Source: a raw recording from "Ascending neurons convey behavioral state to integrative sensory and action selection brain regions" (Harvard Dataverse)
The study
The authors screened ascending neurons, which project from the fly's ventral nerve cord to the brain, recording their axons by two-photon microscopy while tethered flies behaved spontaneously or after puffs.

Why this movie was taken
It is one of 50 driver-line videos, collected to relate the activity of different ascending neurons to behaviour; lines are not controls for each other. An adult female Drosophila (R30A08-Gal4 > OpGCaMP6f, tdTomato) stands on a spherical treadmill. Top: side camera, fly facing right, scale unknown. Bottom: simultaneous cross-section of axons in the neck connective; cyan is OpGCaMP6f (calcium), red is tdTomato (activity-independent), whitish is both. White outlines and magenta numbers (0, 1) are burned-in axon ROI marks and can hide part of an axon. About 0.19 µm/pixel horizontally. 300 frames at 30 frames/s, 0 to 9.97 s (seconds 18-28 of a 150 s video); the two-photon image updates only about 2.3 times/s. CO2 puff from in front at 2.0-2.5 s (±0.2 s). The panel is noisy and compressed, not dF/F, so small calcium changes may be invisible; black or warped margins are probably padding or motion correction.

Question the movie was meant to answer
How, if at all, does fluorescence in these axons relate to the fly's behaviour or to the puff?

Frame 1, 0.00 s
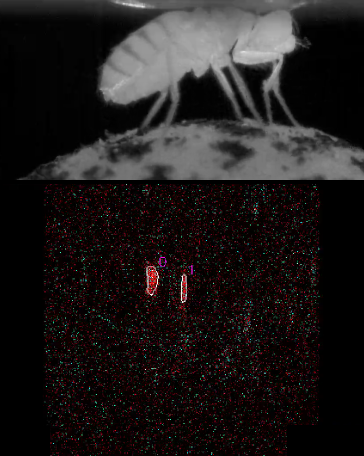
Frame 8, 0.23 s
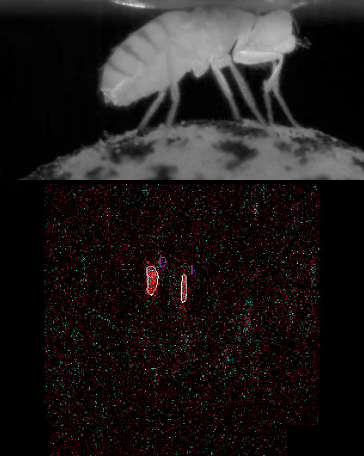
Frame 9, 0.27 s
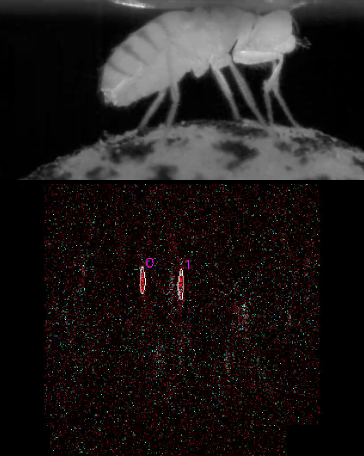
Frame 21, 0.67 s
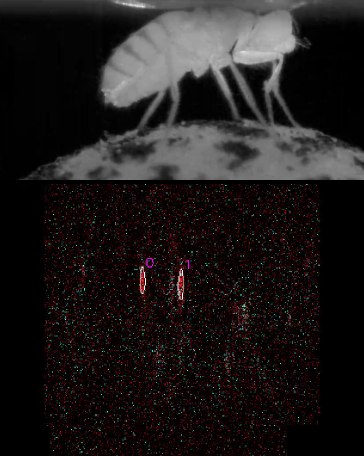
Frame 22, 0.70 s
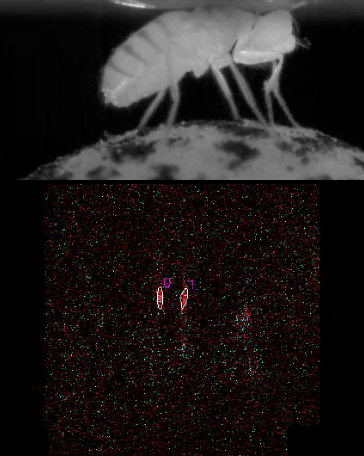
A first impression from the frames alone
Axon 0 gains OpGCaMP6f relative to tdTomato after the puff and keeps it during later quiet standing. Seen: axon 0 is mostly tdTomato in all five scans before the puff. It is mixed during walking and paler from about 7.3 s. At 9.03 s its profile has nearly the same size and tdTomato as at 0.00 s but about half as much OpGCaMP6f again, and it is still raised at 9.47 s with the feet still. Known: GCaMP6f fades over several hundred milliseconds, so a rise lasting over 2 s needs continued calcium entry or a slow non-neural change. Inference: axon 0 may carry a slow movement-history or arousal signal rather than a step or puff signal. The outline adds pale pixels, and drift or display contrast could contribute.

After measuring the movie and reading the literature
One axon's calcium rises gradually during puff-evoked walking
In one excerpt of one fly, one nerve fibre running from nerve cord to brain showed a calcium signal that about doubled over several seconds of walking after a CO2 puff, but the fly then stood still for only about half a second, so the excerpt cannot show that the signal outlasts movement.

What cannot be tested comes first. The claim that axon 0 keeps its calcium signal during quiet standing needs scans from a rest long enough for the indicator to decay. The fly stops at about 9.27 s and moves again at about 9.87 s, so 1 measurable scan, at 9.47 s, falls in the pause. The source cites calcium decay of about 1 s; a high value there is what any walking-related neuron would show, and a rise lasting two seconds is explained by continued walking. Repetition across bouts or flies of this line cannot be tested either.

The rise itself is real in the rendered images. Well inside the outline, OpGCaMP6f relative to tdTomato averages 0.22 in 5 scans before the puff, 0.33 in 8 scans of early walking and 0.52 in 10 later scans; 17 of 18 scans after onset exceed the pre-puff maximum. The matched pair holds: similar area and red at 0.00 and 9.03 s, 1.64 times the green, and no smaller deeper inside. Background stays flat, excluding a display-wide change.

Could processing have produced it? The panel is shrunk, compressed and warped, and profiles change in nearly every scan. The 10 s window was picked from fluorescence traces, favouring large changes. Ratios in other movies also trend over 10 s, even in a nearly motionless fly (0.80 to 0.91 and 0.74 to 0.95 in SS25451). Those changes are much smaller than here, but a slow trend alone is not remarkable. R39G01 stays nearly flat through walking, so walking does not automatically raise the ratio.

Is the build-up slower than the indicator? For axon 0, movement filtered over 4-6 s predicts held-out scans better than over 1 s (R2 0.64-0.66 against 0.40), and a constant response with 1 s filtering rarely imitates this (0.7% of simulations). Against it, axon 1 shows no trend and no slow preference, the rise stops after about 5.4 s, motion is strongest when the ratio is still low, and posture changes as the ratio rises. With one bout, integration, a behaviour-specific response and residual imaging effects cannot be separated.

The source reports that most ascending neurons encode self-motion and probably plots this line in figures I could not view. Running signals lasting seconds to a minute are known in the fly brain (PMC10495430); another study finds walking-related brain activity too precise for general arousal (PMC10168698). What remains new is only a possible slow signal in one R30A08 axon. The 150 s dF/F trace, with several bouts and long rests, would decide.

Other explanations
1. Ordinary movement response whose strength changes with what the fly does. The abdomen bends at about 5.4-7.7 s and motion falls later; direction changes throughout. Against: ratio still high at 8-9.5 s after the abdomen straightens. Includes simple on/off walking, which fits worse. About 50%.
2. Slow movement-history or arousal signal. For: the filter fit. Against: no rest data, one bout, axon 1 lacks it. About 20%.
3. Imaging cause: change of depth, a neighbouring cyan-rich fibre entering ROI 0, imperfect registration, slow ratio drift. For: profile changes in nearly every scan; drift trends in other movies. Against: matched area and red at 0.00 and 9.03 s, no relation to area (rho 0.04), excess present deep inside, size of change. About 20%.
4. Direct puff response. Against: 0.31 and 0.30 at 2.43 and 2.90 s, highest 3-7 s after the puff; but movement and puff start together. About 5%.
5. Display contrast, bleaching or outline bleed. Against: flat background, unchanged red, depth test. About 5%.

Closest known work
Nearest: PMC10495430 (opened, passages): most fly brain neurons follow running, with fitted time constants under 4 s in 41% and over 20 s in 31%, possibly arousal. Same: running signals slower than the indicator. Differs: brain cell bodies rather than neck ascending axons, and many bouts and 18 flies. All that would be new here is that an R30A08 axon may do so, on one bout.
PMC10076225 (source, opened, passages): same recordings; walking, rest and puff ANs; no R30A08 time course in the text read.
PMC10168698 (opened, passages): brain activity follows walking bouts with high temporal precision, which its authors call inconsistent with slower general arousal, though slightly slower than fast walking changes after GCaMP convolution; suggests ascending origin. Counts against an arousal reading by default.
PMC6197219 (opened, passages): same neck imaging of other ascending and descending axons in walking; no slow build-up in the passages read.

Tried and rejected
First script failed on a missing module. First ball-flow attempt was dominated by static shading; repeated after high-pass filtering, with displacement clipped at 30 px and direction confounded with turning. Segmentation in other movies missed small profiles, and position bins can mix neighbouring axons. Search for R30A08 gave nothing specific. Searches for persistent walking signals gave only the brain-wide papers. Fitting a slow filter to axon 1 found nothing.

